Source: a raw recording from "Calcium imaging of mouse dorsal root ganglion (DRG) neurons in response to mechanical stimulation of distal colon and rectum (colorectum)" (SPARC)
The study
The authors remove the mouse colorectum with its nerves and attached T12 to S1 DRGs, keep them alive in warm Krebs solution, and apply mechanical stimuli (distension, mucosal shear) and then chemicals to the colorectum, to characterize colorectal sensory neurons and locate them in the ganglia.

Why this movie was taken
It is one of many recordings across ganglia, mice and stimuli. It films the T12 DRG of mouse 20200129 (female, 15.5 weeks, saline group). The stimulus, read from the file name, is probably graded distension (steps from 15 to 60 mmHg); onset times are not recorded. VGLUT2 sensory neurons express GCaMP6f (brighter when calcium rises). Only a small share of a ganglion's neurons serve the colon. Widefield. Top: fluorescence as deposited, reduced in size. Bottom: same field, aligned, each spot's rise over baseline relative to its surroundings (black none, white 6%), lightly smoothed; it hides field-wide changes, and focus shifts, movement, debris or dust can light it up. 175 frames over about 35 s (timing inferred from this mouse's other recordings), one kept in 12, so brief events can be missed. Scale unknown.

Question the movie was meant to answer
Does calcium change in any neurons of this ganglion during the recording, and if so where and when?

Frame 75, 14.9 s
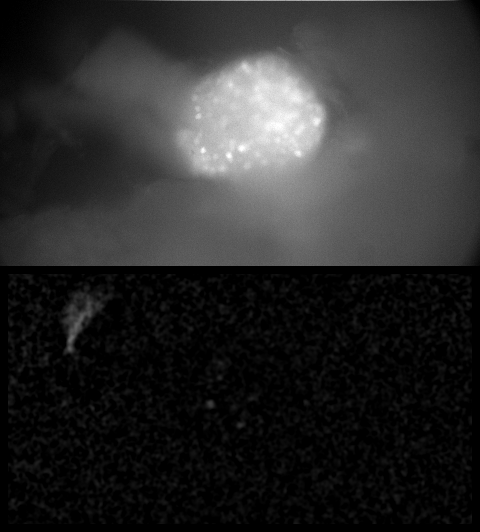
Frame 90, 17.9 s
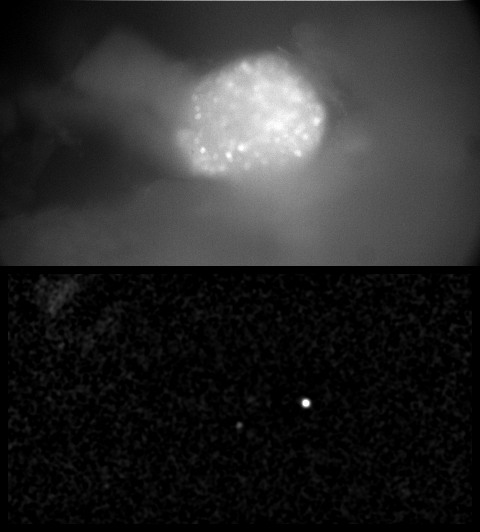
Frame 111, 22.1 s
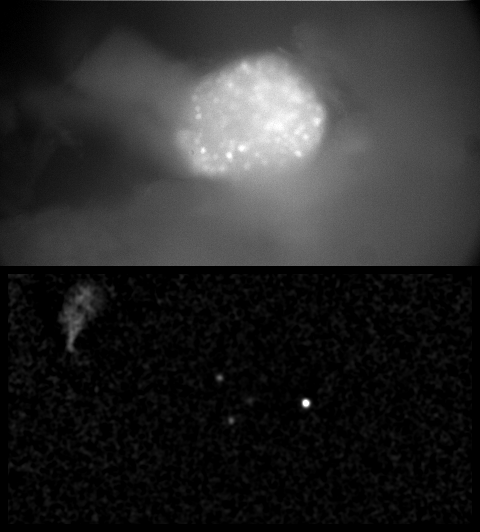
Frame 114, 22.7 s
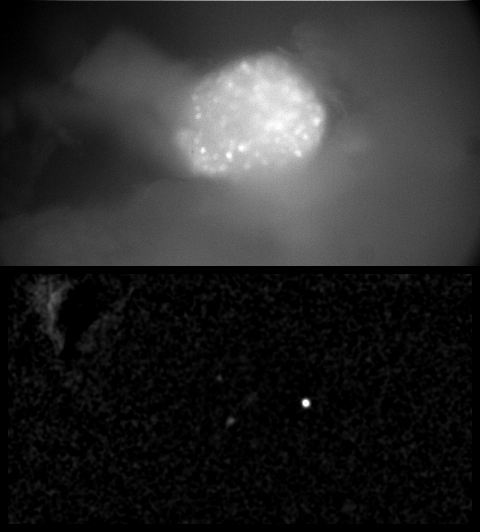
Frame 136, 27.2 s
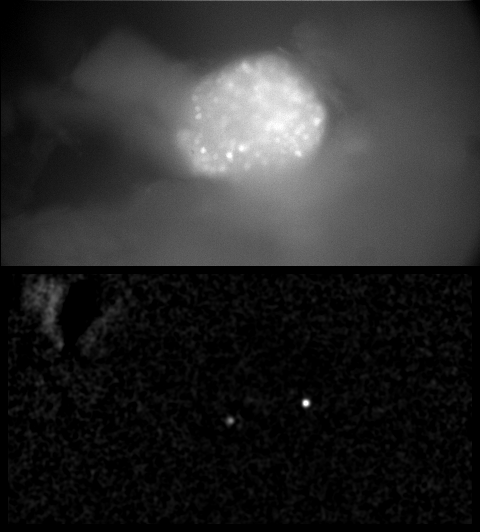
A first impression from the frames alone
One neuron holds a stepwise, sustained calcium rise for about 20 s, peaking early and then slowly declining. Frames and notes: absent at 14.1 s, a first step near 15.5 s, a steep climb to about 18% near 19 s, a plateau near 17% to about 22 s, then a slow decline with a stall near 31.4-32.0 s, still about 4% up at 35 s. The spot stays compact while the loose tissue beside the strand swings repeatedly. Known: single-spike GCaMP6f signals recover in one to two seconds, so this needs continued calcium entry or slow release. Inference: a slowly adapting afferent, a spontaneous train running down, or a slow store or mitochondrial tail. An early peak followed by decline would not be simple tracking of rising pressure.

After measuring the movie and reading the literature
One sensory neuron stays lit for 20 seconds
In 1 of 6 recordings of the same ganglion, one sensory neuron brightened in two stages, peaked about four seconds later and faded over the next 16 seconds; its main rise coincided with a tissue jolt that probably marks one gut-stretching step, but it ignored the next two steps, and activity across the ganglion was not tied to the steps, so whether the gut drove it is unknown.

What cannot be settled comes first: there is no pressure log, nerve block, full-rate data or repeat at exactly this focus, so the cause is untested. What is seen is one neuron, once, in 1 of 6 recordings of one ganglion.

The event itself is solid. In the deposited fluorescence the cell is flat for 14 s, starts up by 15.1 s, pauses near 4%, climbs steeply at 16.3 s, peaks at 14-16% near 18.8 s, and declines almost linearly, still 3% up at 35 s. It stays compact and in place while its surroundings are flat and sharpness hardly changes. Processing of the lower panel did not create it; frame thinning and 8-bit depth do limit its fine shape.

The tissue supplies a probable clock. The ganglion jolts in blocks of about 5 s, every 6.4 s, in the three probable distension movies; the shear movies lack that pattern, though two have jolts of their own. This fits the published 5-s steps. Pressures are inferred. On this clock the neuron stirs as step 1 ends, climbs as step 2 begins, and declines through steps 3 and 4: 1 of 4 steps. So it does not follow pressure, as the reader suspected.

A gut origin is possible but unproven. A match within 0.2 s to one of four onsets has about a 5% chance before allowing for seven active cells. In lyr3_2, a probable distension near this focus, the site stays below 1%, where an injected copy reads 3.4-14.6% depending on blur. Across three distension movies, 7 of 51 steep rises fell near step onsets, with about 6 expected by chance. Five of seven active spots in a shear movie without jolts also hold sustained events. Faint brightening at the site before the first step and at the end of that shear movie points the same way, but three equally large dips weaken the second. I put ongoing firing at 55% and a running-down stretch afferent at 37%.

The slow shape is ordinary. The nearest paper opened, PMC7991386, reports 1.31-s single-spike events and summed signals at higher rates; long trains give plateaus in DRG decay (PMC6709205). Continued firing and slow clearance were not separated. What is left as new is one unreplicated trace.

Three adjacent spots lit mostly in turn across two recordings, but two overlapped twice, so chance suffices.

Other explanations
1. Distension-evoked, running-down afferent with inferred threshold near 30 mmHg: about 37%. For: timing at the second jolt; silent in the same-layer shear movies apart from a 2% late rise. Against: no added response at steps 3 and 4, which the authors' high-threshold class shows; absent in lyr3_2, where blur of up to 4 px would still leave 3.4%. Desensitisation could explain both; untested.
2. Release (off) response to step 1, then step 2: a sub-case of 1. One event; untestable.
3. Slow store or mitochondrial tail after a short burst: compatible with either origin, untested. A plateau in the decay after more than 50 spikes is published for DRG GCaMP6s.
4. Local spread among neighbours or a slowly moving bright object: about 4%. Spots at x=296, 300 and 305 lit mostly in turn, but 300 and 305 were both up at the end of lyr2_2 and at 2-4 s here, and 300 fired without 305 in lyr3_2. Each rises and fades in place, against a moving object.
5. Focus, motion, dust, flicker or processing artefact: 2% or less.

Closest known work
Nearest: PMC7991386 (opened). Same: preparation, indicator, stimulus, summed sustained signals, high-threshold cells. Differs: this neuron answers 1 of 4 steps, declines through later ones and does not repeat. What is left as new is one unreplicated trace.
PMC6513768 (opened in part): L5-S1 version; distension traces by caption, baseline build-up above 0.5 Hz, 1-2 s recovery. Differs: no single-step responder in the passages read.
PMC6709205 (opened at passages): DRG GCaMP6s; more than 50 spikes can give a plateau in the decay or a change of slope in the rise. Same shape features; differs in cells (parvalbumin), electrical drive, slower indicator.
PMC11017743 (opened at passages): spontaneous calcium transients in L4 DRG in vivo, many silenced by lidocaine on the nerve. Same idea of ongoing activity; differs in inflamed paw, GCaMP6s.
PMC7928449 and PMC9916822 (search results only, not opened): possible DRG neighbour coupling.

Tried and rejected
Motion or focus as cause (rejected). Saturation as cause of the plateau (not supported; slight clipping at the top possible). Signal following rising pressure (contradicted on inferred step times). Dependable distension response (not supported: 1 of 4 steps, absent in lyr3_2 with injection control). Population locking to steps (7 of 51, no excess). Field-wide or neighbour-shared signal (rejected). Bright first image row as stimulus marker (same ramp in shear and distension files). First report's statement that z values alone show the glimmers (weakened by the local-maximum count) and the 8% for local spread (lowered to 4%). First registration script failed and was rerun.

